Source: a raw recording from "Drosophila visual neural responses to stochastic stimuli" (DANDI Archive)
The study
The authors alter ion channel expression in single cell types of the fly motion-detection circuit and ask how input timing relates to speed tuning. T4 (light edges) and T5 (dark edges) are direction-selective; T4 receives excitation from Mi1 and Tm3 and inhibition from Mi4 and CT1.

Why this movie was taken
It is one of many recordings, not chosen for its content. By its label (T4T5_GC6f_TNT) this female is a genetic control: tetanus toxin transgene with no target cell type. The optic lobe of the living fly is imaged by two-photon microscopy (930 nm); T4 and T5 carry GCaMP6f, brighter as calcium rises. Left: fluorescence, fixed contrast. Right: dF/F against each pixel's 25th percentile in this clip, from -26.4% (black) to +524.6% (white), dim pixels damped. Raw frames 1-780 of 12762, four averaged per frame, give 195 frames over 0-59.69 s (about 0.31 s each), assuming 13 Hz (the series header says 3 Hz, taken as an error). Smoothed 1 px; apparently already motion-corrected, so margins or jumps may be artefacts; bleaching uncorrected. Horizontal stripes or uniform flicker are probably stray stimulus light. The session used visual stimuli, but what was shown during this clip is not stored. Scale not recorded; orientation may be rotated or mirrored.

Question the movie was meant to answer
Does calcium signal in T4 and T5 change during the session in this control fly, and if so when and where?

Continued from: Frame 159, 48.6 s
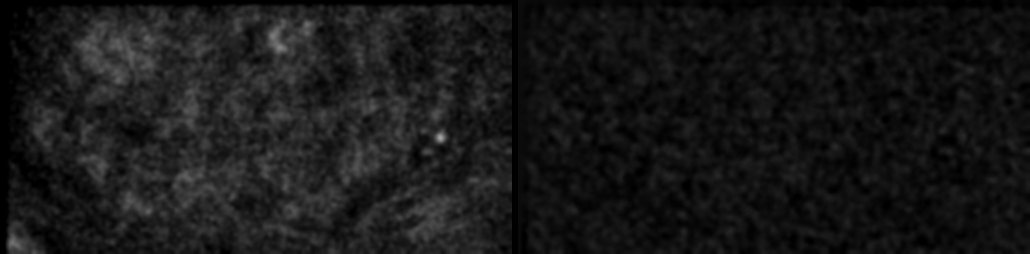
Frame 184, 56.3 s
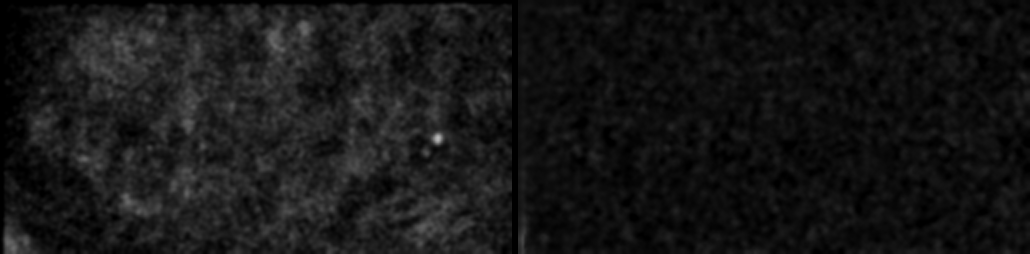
T4 and T5 processes stay close to resting calcium after the fourth wave, apart from a weak, local rise near the upper margin. From 49.2 to 50.8 s two patches there brighten slightly in GCaMP6f fluorescence, with a barely visible dF/F increase greatest near 49.8 s, and they have largely faded by 51.1 s. The compact spot stays sharp from 49.2 to 50.5 s, which favours a little drive to a few columns or branches over a change of focus, though the rise is near noise. Elsewhere no group rises above noise through 56.3 s. As after the earlier waves, there is no sign of rebound or a return sweep.

The compact spot dims at 51.1 s, almost disappears at 52.3 s and is bright again by 52.6 s, while a blank margin widens, so the tissue probably moved briefly both sideways and in depth; a weaker dimming follows at 54.5 s. The spot's fixed position therefore excludes sideways shifts better than focal ones. Even so, this drift produced no wave, which supports a neural origin for the strong, ordered responses.

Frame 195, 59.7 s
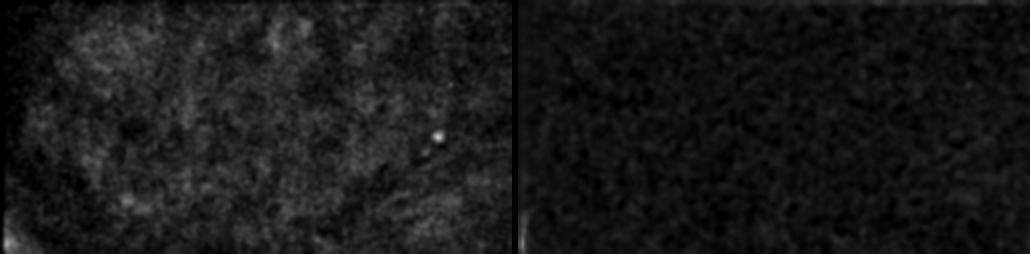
T4 and T5 processes stay near resting calcium to the end of the clip, apart from one weak, local rise that never becomes a wave. From 57.2 to 57.5 s a few patches and a short oblique process in the upper neuropil, at the end far from the compact spot, brighten in both GCaMP6f fluorescence and dF/F. By 57.8 s they are gone, and an even fainter spot lies in the lower neuropil. The compact spot blurs slightly at 57.2 s but keeps its place, so a few columns or branches may have been briefly depolarized, by a weak stimulus or spontaneous input, with a small focal shift still possible. Faint streaks over the presumed tract at 59.1 and 59.7 s look more like slight movement than calcium entry.

Over the minute, this control fly's T4/T5 processes showed four brief waves, two toward the compact spot and two away, each returning to rest. The opposite directions used two adjoining, mostly separate strips. That pattern fits working, direction-selective circuitry driven by motion, though without the stimulus record it cannot be confirmed.

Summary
T4 and T5 neurons compare differently timed inputs from neighbouring points in the eye. In other work, preferred motion depolarizes them, calcium enters, and their terminals signal to one of four lobula plate layers, one per direction (PMC5582866). Here GCaMP6f reports that calcium in packed, probably lobula plate, processes.

After a broad rise at 0.3 s that faded over about 2 s, the processes rested most of the minute, apart from weak patches (for example 8.6-10.2, 49.8 and 57.2 s) that could be local activity, noise or tissue movement. Four waves interrupted this rest. The first (11.1-14.2 s) and second (23.1-25.8 s) ran along the neuropil's lower border toward the compact spot; the third (32.6-36.0 s) and fourth (45.2-48.0 s) ran away from it through an adjoining inner strip. Neighbouring groups rose several-fold and mostly recovered within about a second, as calcium was cleared and GCaMP6f unbound. This relay fits edges or bars crossing successive retinotopic columns. Three of four other control flies examined responded at similar times (near 11-13, 23-25, 34-36 and 46-47 s), so a shared stimulus sequence is likely, though its content is unknown. No rebound or return sweep was seen.

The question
The movie largely answers it. Calcium clearly changes in this control fly, briefly and locally. The first wave is well advanced at 13.2 s near the compact spot; the third starts there after the quiet frame at 32.3 s and leaves a residue along the opposite edge at 36.0 s. The second and fourth are narrower, clearest at 24.0 and 47.4 s. By 59.7 s the cells are at rest, with no sustained rise. Resting neuropil fluorescence varies by less than a tenth between quiet periods, so bleaching is slight. The separate strips suggest direction selectivity, but T4 versus T5 and layer identity cannot be determined, and one minute cannot represent the whole session.

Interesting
1. Opposite directions of travel used different processes. The most active tenth of the neuropil overlapped by about half within a direction (waves 1 and 2, or 3 and 4) but by 2-8% between directions. Neighbouring lobula plate layers with opposite preferences would explain this. I am confident of the separation, less so of the layers. Align the recording to the stimulus log and add a layer marker.

2. Each direction gave a broad wave, then a narrower one about 12 s later. T4 and T5 might be answering light and dark edges separately, or the cells might adapt, or the stimuli might differ. In another control fly the second wave of each pair was nearly as broad, so strong adaptation is not the rule. Randomize polarity and vary intervals.

3. A weaker set near the upper margin swept in step with the first three waves, clearest at 13.8, 25.2 and 32.9 s. It could be another layer, or another branch of the same cells. I am fairly sure of the response but not its identity. Image several depths with sparsely labelled cells.

